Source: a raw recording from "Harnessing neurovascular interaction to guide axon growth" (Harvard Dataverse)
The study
The authors grow microvessels from human brain endothelial cells (hCMEC/D3) and pericytes in a collagen/hyaluronan gel inside a microfluidic device, and examine the vessels' barrier and their relation to axons. No neurons or axons are described in this assay.

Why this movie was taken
It is one of several fields recorded in pilot device 5 (pilot status inferred, May 2017, about culture day 6; culture condition unknown) for the barrier assay. 4-kDa FITC-dextran is perfused through the gel, outside the vessels; no thrombin is mentioned for this file. Live, single confocal plane, one grey channel (488 nm) showing both GFP pericytes (bright cells) and dextran (diffuse); endothelial cells are unlabelled, and anything that keeps dye out looks dark. The field need not contain a lumen. 1.24 µm/pixel; 204 frames over 132.8 min, with pauses; step 30 s, about 40 s from frame 128. Pump: unknown at first, 1 µL/min from frame 67 (40.2 min), 3 µL/min from frame 128 (78.8 min). Perfusion onset is unrecorded. Fixed contrast, gamma 0.7; the detector saturates in places. Not registered, so drift can move cells or take them out of plane; abrupt view changes at frames 126 and 127 and occasional horizontal seams are artefacts.

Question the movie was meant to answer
How does the dextran signal change over time in the gel and in any cells or vessel lumens in the plane?

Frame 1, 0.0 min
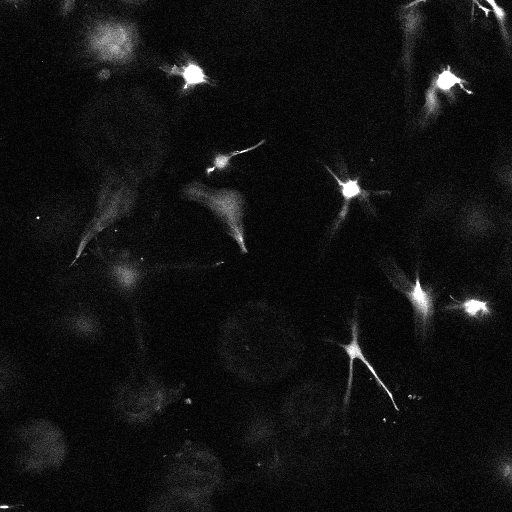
This gel is a small model of the brain microvessel wall. Endothelial cells line the tubes and, in brain capillaries, seal their borders with tight junctions, while pericytes reach along the outside, stabilising the wall and signalling to the endothelium. The collagen/hyaluronan matrix between them is porous, so 4-kDa dextran, only a few nanometres across, should move through it easily by diffusion and flow. Intact plasma membranes should exclude it, and a tight endothelium should slow it. Because the tracer is delivered outside the vessels, the test runs from tissue side to lumen: a sealed lumen would stay dark as the gel brightens, and a leaky one would fill.

At this moment little or no dextran appears to have reached this plane, since the matrix between cells is nearly black. Almost all the signal is GFP in pericytes. Several have compact bodies with thin, sometimes branched processes, so they have spread and are probably gripping collagen fibres; the hazy discs and broad smears are probably cells or processes above or below the plane. The pericytes lie scattered, without outlining an obvious tube. Unlabelled endothelium or an empty lumen would be as dark as the gel, so neither a vessel nor its barrier can be judged yet.

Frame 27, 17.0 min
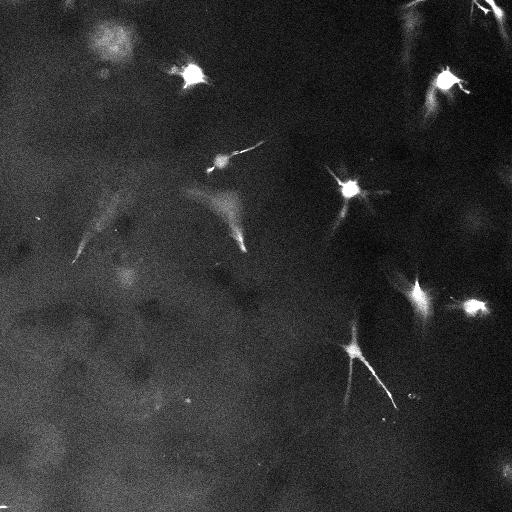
The gel is now filling with dextran. On the acquisition clock, which includes the pauses, the matrix stays nearly dark through about 5 min, is clearly brighter on the source side when imaging resumes at 8.4 min, and keeps brightening to 15.4 min, when the far side has only about a quarter of the source-side signal. The front is a smooth slope over hundreds of micrometres. A 4-kDa dextran, with a diffusion coefficient in water of about 130–150 µm²/s [PMC3821608], would diffuse roughly 400 µm in ten minutes, so diffusion alone could explain it, though slow flow may help.

As dextran surrounds them, previously invisible structures appear as dark silhouettes, some rounded and some elongated, from about 11–13 min. These are probably unlabelled endothelial cells whose membranes keep the tracer out, although pieces of vessel or dense matrix are possible. None is yet a clear, continuous lumen, so endothelial tightness remains untested.

The pericytes hold their positions and main shapes. The fainter ones fade into the tracer background, and some processes also dim where there is little dextran, suggesting bleaching or a small focus shift rather than retraction.

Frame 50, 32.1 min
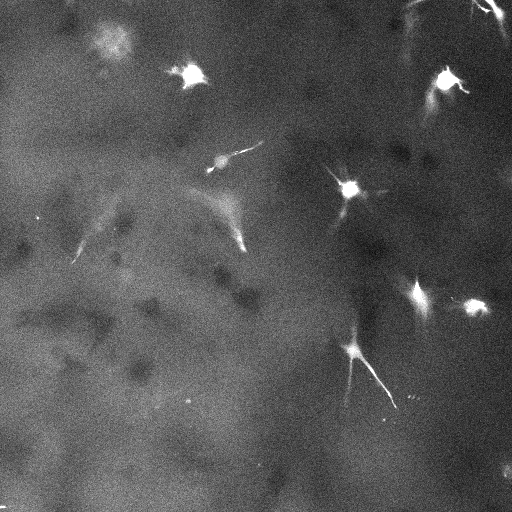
Dextran is now permeating the whole plane, and the cells are keeping it out. From 15.4 to 26.9 min the matrix signal roughly doubles on the source side and nearly triples on the far side, which was almost dark, so the gradient becomes shallower and no region lies beyond the tracer's reach. The gradual, smooth spread still fits diffusion through open pores, with or without slow flow.

As tracer arrives around the far-side pericytes, new rounded silhouettes emerge there from about 19–21 min, while those nearer the source sharpen without filling. This supports the reading of unlabelled cells, probably endothelial, with intact membranes, and suggests little uptake over these minutes. Their residual grey could be light from dextran above and below. Broader, blurred dark areas, including one between two branched pericytes, could be vessel segments, cell clusters or denser matrix. None has a clear wall and lumen, so endothelial tightness is still untested.

The pericytes neither migrate nor contract visibly; their faint processes mainly lose contrast against the brighter gel.

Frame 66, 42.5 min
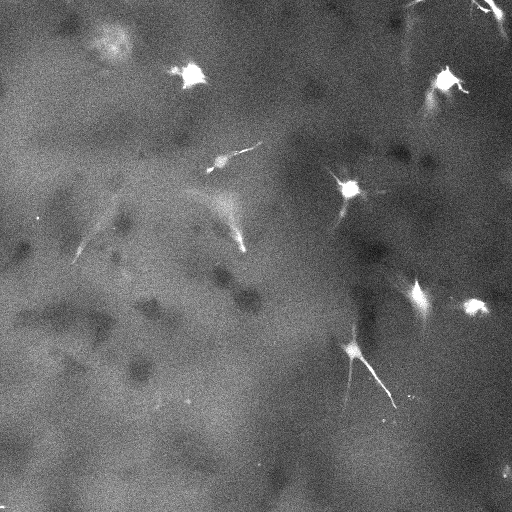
The gel is still loading, though more slowly. From 26.9 to 34.9 min the matrix gains about a quarter more dextran signal on the source side and over a third on the far side, at roughly two thirds of the earlier overall rate. Slowing is expected as concentration differences shrink and diffusion delivers less net tracer. The source side remains brighter, but the far side is catching up, so this is not yet a steady state.

The unlabelled cells still exclude dextran: their silhouettes keep their shapes and stay at about half the brightness of the gel around them as that gel brightens, arguing against rapid uptake or membrane rupture. The dark region between the two branched pericytes now stands out more clearly as a rounded part and an elongated part beside the lower pericyte. It could be a chain of endothelial cells or a short vessel segment, but without a resolved wall its darkness cannot be credited to a tight endothelium.

The pericytes stay anchored, with no clear process growth or retraction.

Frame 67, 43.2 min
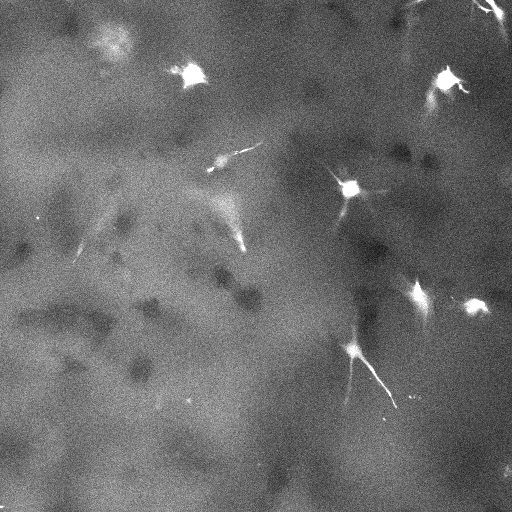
Dextran keeps entering the gel while imaging pauses from 34.9 to 40.2 min. When imaging resumes, now at 1 µL/min, the matrix signal is about 7% higher on the source side and 13% higher on the far side, so the gradient is slightly shallower. In five minutes a 4-kDa dextran could diffuse roughly 300 µm, so continued slow loading can explain this without faster flow. The frame opens the new pump setting, and the gain across an unobserved pause cannot be assigned to it.

The unlabelled cells, probably endothelial, still exclude the tracer, lightening only in step with the gel around them. On the source side, an arched silhouette could be elongated cells joined end to end or a short vessel segment cut obliquely, but it shows no resolved wall or lumen, so endothelial tightness remains untested. The pericytes stay in place within a micrometre, without visible contraction.

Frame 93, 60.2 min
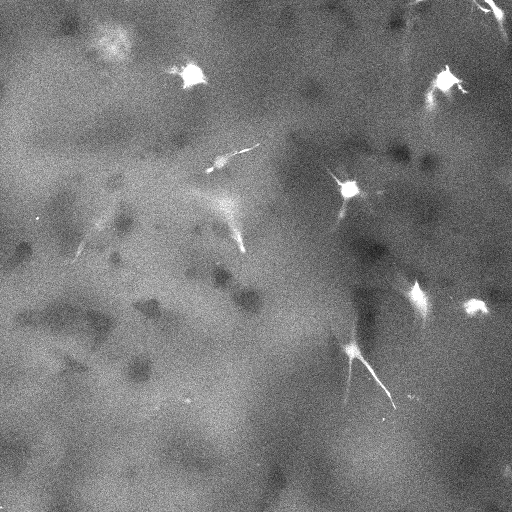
The gel goes on loading steadily at 1 µL/min. Between 40.2 and 53.2 min the matrix gains about 15% in dextran signal on the source side and 23% on the far side, smoothly and without a new front. The far side rises proportionally faster, so the gradient is slowly flattening, as expected of tracer still spreading from a maintained source rather than of supply already balanced by loss. The loading is slower than before the pause and shows no jump that would mark the pump setting. The broad dim patches keep their places, which fits dye-excluding cells or vessels just outside the plane, or denser matrix, better than gel still waiting for dextran.

The unlabelled cells, probably endothelial, remain dark about 40 min after tracer reached them, so their membranes still exclude it. The elongated region beside the lower branched pericyte does not fill either, but without a resolved wall it is not evidence of a tight endothelium.

The pericytes stay anchored. One side process of the upper branched cell fades, through lost contrast or a small focus change rather than clear remodelling.

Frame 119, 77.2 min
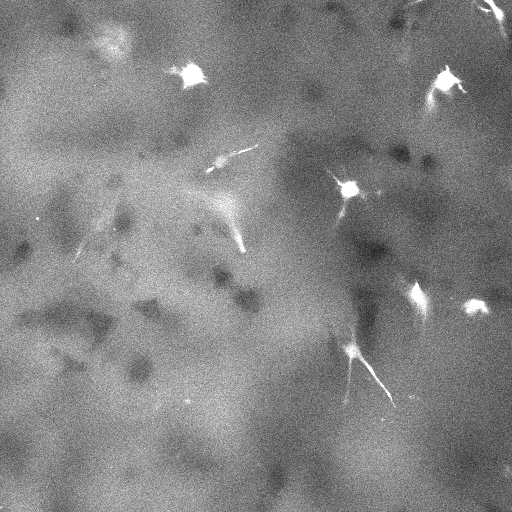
The gel is still gaining dextran, with no plateau. Between 53.2 and 66.1 min the matrix signal rises about 11% on the source side and 16% on the far side, well above frame-to-frame flicker, and the gradient flattens a little further. After about 26 min at 1 µL/min this fits continued spreading from a maintained source, with the rate easing as concentration differences shrink. The source side stays brighter, partly perhaps from uneven illumination. This slow, smooth climb, rather than a flat level, is the baseline against which the later pump step must be judged.

The unlabelled cells, probably endothelial, still exclude tracer nearly an hour after it reached the gel, with no filling or obvious bright spots inside them; a little endocytosis could still go undetected. The elongated region beside the lower branched pericyte also stays dark, but without a visible wall it does not test the endothelial barrier.

The pericytes neither move nor contract visibly. Fine processes soften against the brighter gel.

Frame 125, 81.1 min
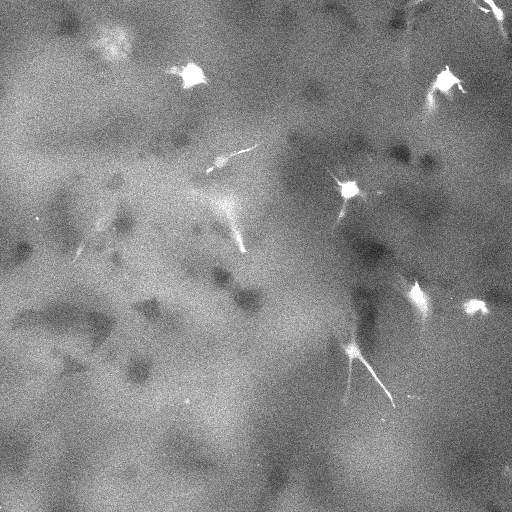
The gel continues its slow loading at 1 µL/min. In the three minutes from 66.1 to 69.1 min the matrix signal rises about 2–3%, the same pace as before, and the source-to-far-side gradient hardly changes. A 4-kDa dextran would diffuse only some 200 µm in this time, so little redistribution is expected across a gradient that is already gentle.

The pericytes hold their positions and branch layout to within a micrometre, so nothing is visibly stretching or displacing the matrix that probably anchors them. The unlabelled cells, probably endothelial, stay as dark relative to the gel as before, with no sign that their membranes leak. The arched silhouette and the elongated one beside the lower branched pericyte keep their outlines, and neither resolves into a walled lumen, so the endothelial barrier remains untested.

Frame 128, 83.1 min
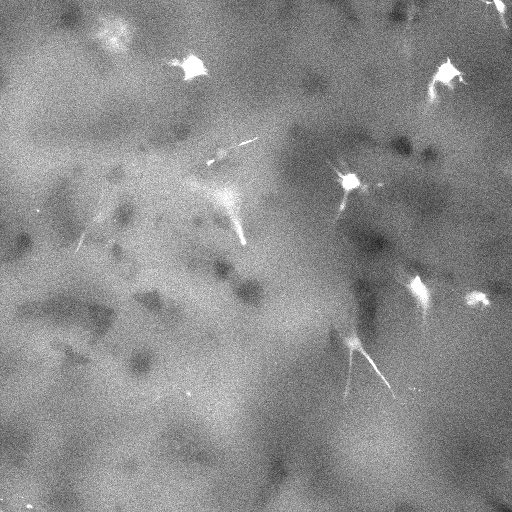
The gel keeps loading slowly up to the pump change. At 78.8 min, the first frame at 3 µL/min, after a pause of nearly nine minutes, the matrix signal is about 5% higher on the source side and 7% higher on the far side than at 69.1 min. That is no faster than the preceding trend, and a first frame cannot yet show a response to the new setting.

The pericytes and unlabelled cells all shift together by about 9 µm, keeping their spacing. Most of the shift appears at 70.1 min, still at 1 µL/min, just after the view jumped briefly to another field at 69.6 min, and another field of the same device moves similarly. Repositioning of the stage or device therefore explains it better than migration, pressure or local gel stretching.

The unlabelled cells, probably endothelial, still exclude dextran. The elongated pericyte near the field's centre loses about half its body contrast across the same jump while a source-side pericyte's process becomes crisper, fitting a new focal plane rather than retraction or growth. The elongated dark region beside the lower branched pericyte stays unfilled but lacks a resolved wall, so endothelial tightness remains untested.

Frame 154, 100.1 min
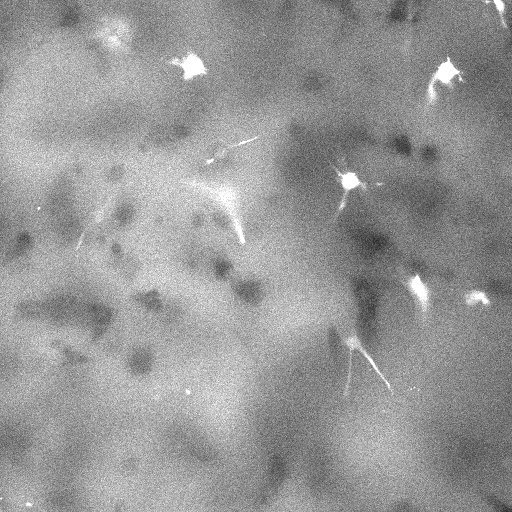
The gel gains dextran steadily during the first 18 min at 3 µL/min. Between 78.8 and 96.6 min the matrix signal rises about 12% on the source side and 15% on the far side, smoothly and without a front, so the gradient flattens a little. The pace matches that before the step, so tripling the pump setting has not visibly accelerated transport in this plane. Diffusive loading could still be limiting, or the extra flow may largely bypass the gel; flow in this plane is not measured.

The unlabelled cells, probably endothelial, still do not fill, and the elongated region beside the lower branched pericyte stays dark without a resolved wall, so endothelial tightness remains untested.

The central pericyte's arm toward the source side becomes clearer while its opposite tip stays put. A neighbouring elongated pericyte's rounded body fades further into the brightening gel, so changing contrast and slow focus drift are likelier than process growth or retraction.

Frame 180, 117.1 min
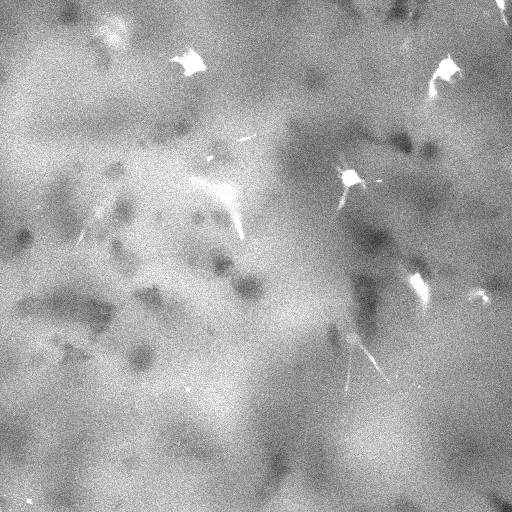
The gel gains more dextran on both sides. Between 96.6 and 115.6 min the matrix signal rises about 12% near the source and 16% on the far side, so the gradient flattens further. The pace is unchanged or slightly slower until about 110 min, then roughly doubles in the last few minutes. Because this comes half an hour after the step to 3 µL/min, it is not a prompt response to the pump.

The unlabelled cells, probably endothelial, still exclude tracer. One rounded silhouette near the upper branched pericyte keeps a thin dark extension, possibly a cell process. The elongated region beside the lower branched pericyte stays dark with no resolved wall, so barrier tightness remains untested.

At about 100.7 min all cells shift together by about 4 µm, and other fields of the same device shift alike, so the stage or device moved. At the same moment the elongated central pericyte loses its middle while both ends stay put, and the lower branched pericyte's body fades. This sudden, shared timing makes a change of focal plane likelier than retraction.

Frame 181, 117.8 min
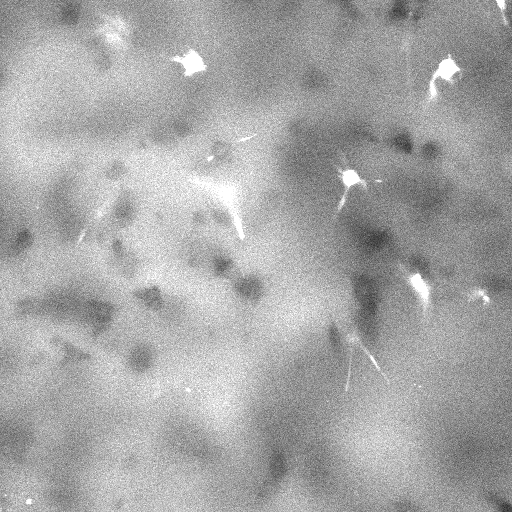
The gel and its cells stay essentially unchanged over this minute, from 115.6 to 116.6 min. The matrix signal rises about 1% on both sides, in line with the faster creep of the last few minutes, and no front is visible. A 4-kDa dextran would diffuse only on the order of 100 µm in this time, so slow loading would look like this. The interval alone says nothing new about delivery at 3 µL/min.

The unlabelled cells, probably endothelial, still exclude tracer. The thin dark extension from the rounded cell near the upper branched pericyte and the small tapered silhouette beside the lower branched pericyte keep their contrast within noise, so neither grows nor retracts. The larger elongated region there also stays dark, with no resolved wall around a lumen, so endothelial tightness remains untested.

The pericytes stay anchored, without visible contraction.

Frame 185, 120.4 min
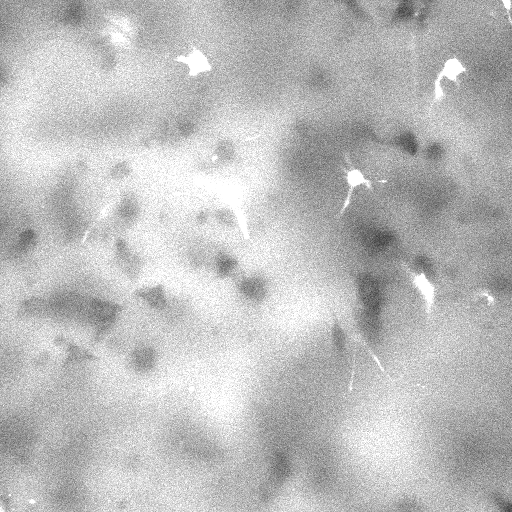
A surge of dextran enters the gel. From 116.6 to 119.2 min the matrix signal rises about 18% near the source and 24% on the far side, several times faster than the preceding creep. The rise begins at about 117.5 min at the source corner and reaches the opposite side less than a minute later. Diffusion would cover only about 100–150 µm in that time, against a field some 630 µm wide, so flow carrying richer dextran through the gel, or arriving from above or below the plane, is the likeliest cause. Focus or illumination is unlikely: the rise is staggered across the field, and one other field of the same device surges at the same time while two others gain much less. The pump setting last changed almost 40 min earlier, so what upstream change released the surge is unknown.

The unlabelled cells, probably endothelial, lighten only in proportion to the gel and stay near half its brightness. This fits out-of-plane light better than sudden leakage. The elongated region beside the lower branched pericyte also stays dark, without a resolved wall, so endothelial tightness remains untested. Fine pericyte processes lose contrast against the brighter gel. All cells shift together by about 5 µm, as they do in other fields, so the device or stage moved; the pericytes do not visibly contract.

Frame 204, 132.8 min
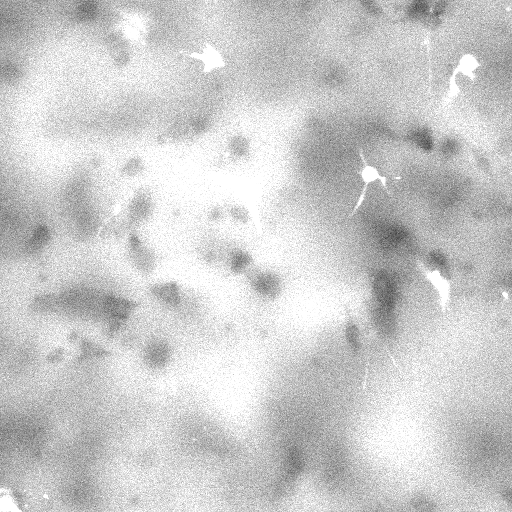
The gel completes its surge and settles at a new, nearly uniform dextran level. From 119.2 min the matrix signal rises a further 7% on the source side and 18% on the far side, levels off by about 122–123 min and holds for the last ten minutes. The far edge now nearly matches the source edge, although the middle of the source side stays brightest and partly saturates, so the central pericyte merges into the background. Two other fields of the same device surge only now, several minutes later, which fits dye-rich fluid spreading through the device and not a lamp or detector change. In other collagen gels, strong flow also flattens concentration profiles [PMC7617951]. Why it began long after the pump step remains unknown.

All cells shift away from the source by about 18 µm, mostly after 126 min, with spacing kept. Other fields drift the same way at the same time, so movement of the device or stage is likelier than migration, and there is no local stretching.

The unlabelled cells, probably endothelial, keep about the same darkness relative to the gel some two hours after tracer reached the plane, arguing against substantial uptake or leakage. A rounded silhouette now sits exactly where the elongated pericyte's body was. The elongated region beside the lower branched pericyte also stays dark, but no walled lumen ever resolves. The movie therefore shows gel loading and cellular exclusion, not endothelial tightness.

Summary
Endothelial cells and pericytes share a porous collagen/hyaluronan gel. Small dextran can move through the pores, while intact plasma membranes should exclude it and a tight endothelium should slow its passage from gel to lumen.

On the acquisition clock, which includes the pauses, the matrix is nearly free of dextran until about 5 min, fills clearly by 8.4 min and is permeated by 27 min. This smooth spread fits diffusion, possibly with slow flow. Loading then slows but never stops: the gel holds roughly a third of its final signal at 35 min, half at 70 min and three quarters at 117 min, and the source-to-far-side gradient flattens throughout. Neither 1 µL/min (from 40.2 min) nor 3 µL/min (from 78.8 min) brings a prompt acceleration. A surge from about 117 to 122 min then crosses the field too fast for diffusion, nearly abolishes the gradient and leaves a stable plateau. Its timing differs between fields of the device, so flow or richer supply is likelier than focus or illumination.

Unlabelled cells, probably endothelial, appear as silhouettes as tracer surrounds them and remain near half the brightness of the gel. Pericytes neither migrate nor contract visibly; the shared shifts also occur in other fields, so the device or stage moved, with changes of focus.

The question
The movie answers the question partly. For the gel, the course is clear: dark at first, rapid filling to about 35 min, steady slower loading to 117 min, a surge, and a plateau from about 122 min. What triggered the surge is not recorded, and saturation hides some of the final source-side level.

For cells, the same frames show persistent exclusion. The silhouettes lighten in proportion to the gel, probably from out-of-plane light, so slight uptake cannot be excluded. Uptake by bright pericytes cannot be read, because GFP shares the channel.

For lumens, there is no answer: no walled lumen resolves, so endothelial permeability remains untested.

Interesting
1. The dextran surge begins almost 40 min after the last recorded pump change. Another field rises with it and two others several minutes later, suggesting dye-rich fluid moving through the device, perhaps after an upstream resistance cleared or an inlet changed. Confidence: high that the gel gained dye, low in the trigger. Test: log inlet pressure and track beads in the gel.

2. A dark cell body replaces the middle of the elongated central pericyte. Its GFP body is visible at 69.1 min, dims abruptly with the view shifts at about 70 and 101 min, and by 132.8 min a rounded silhouette sits in the same place. Focus probably moved to a dimmer level of the same cell or to an unlabelled neighbour, while the gel became brighter than its GFP. Some other silhouettes may therefore also be dim pericytes. Confidence: high in the change, low in the identity. Test: separate dye colours, an endothelial marker and z-stacks.

3. Unlabelled cells lie against pericytes, notably beside the lower branched cell and at the tip of the pericyte above it (115.6, 132.8 min). This could be early endothelial–pericyte association or chance overlap. Confidence: moderate for proximity, low for contact. Test: CD31 and N-cadherin staining in 3D.

4. Broad dim patches persist after loading, suggesting out-of-plane vessels or dense matrix. Confidence: moderate that they are stable structures. Test: z-stacks with collagen reflection imaging and local FRAP.

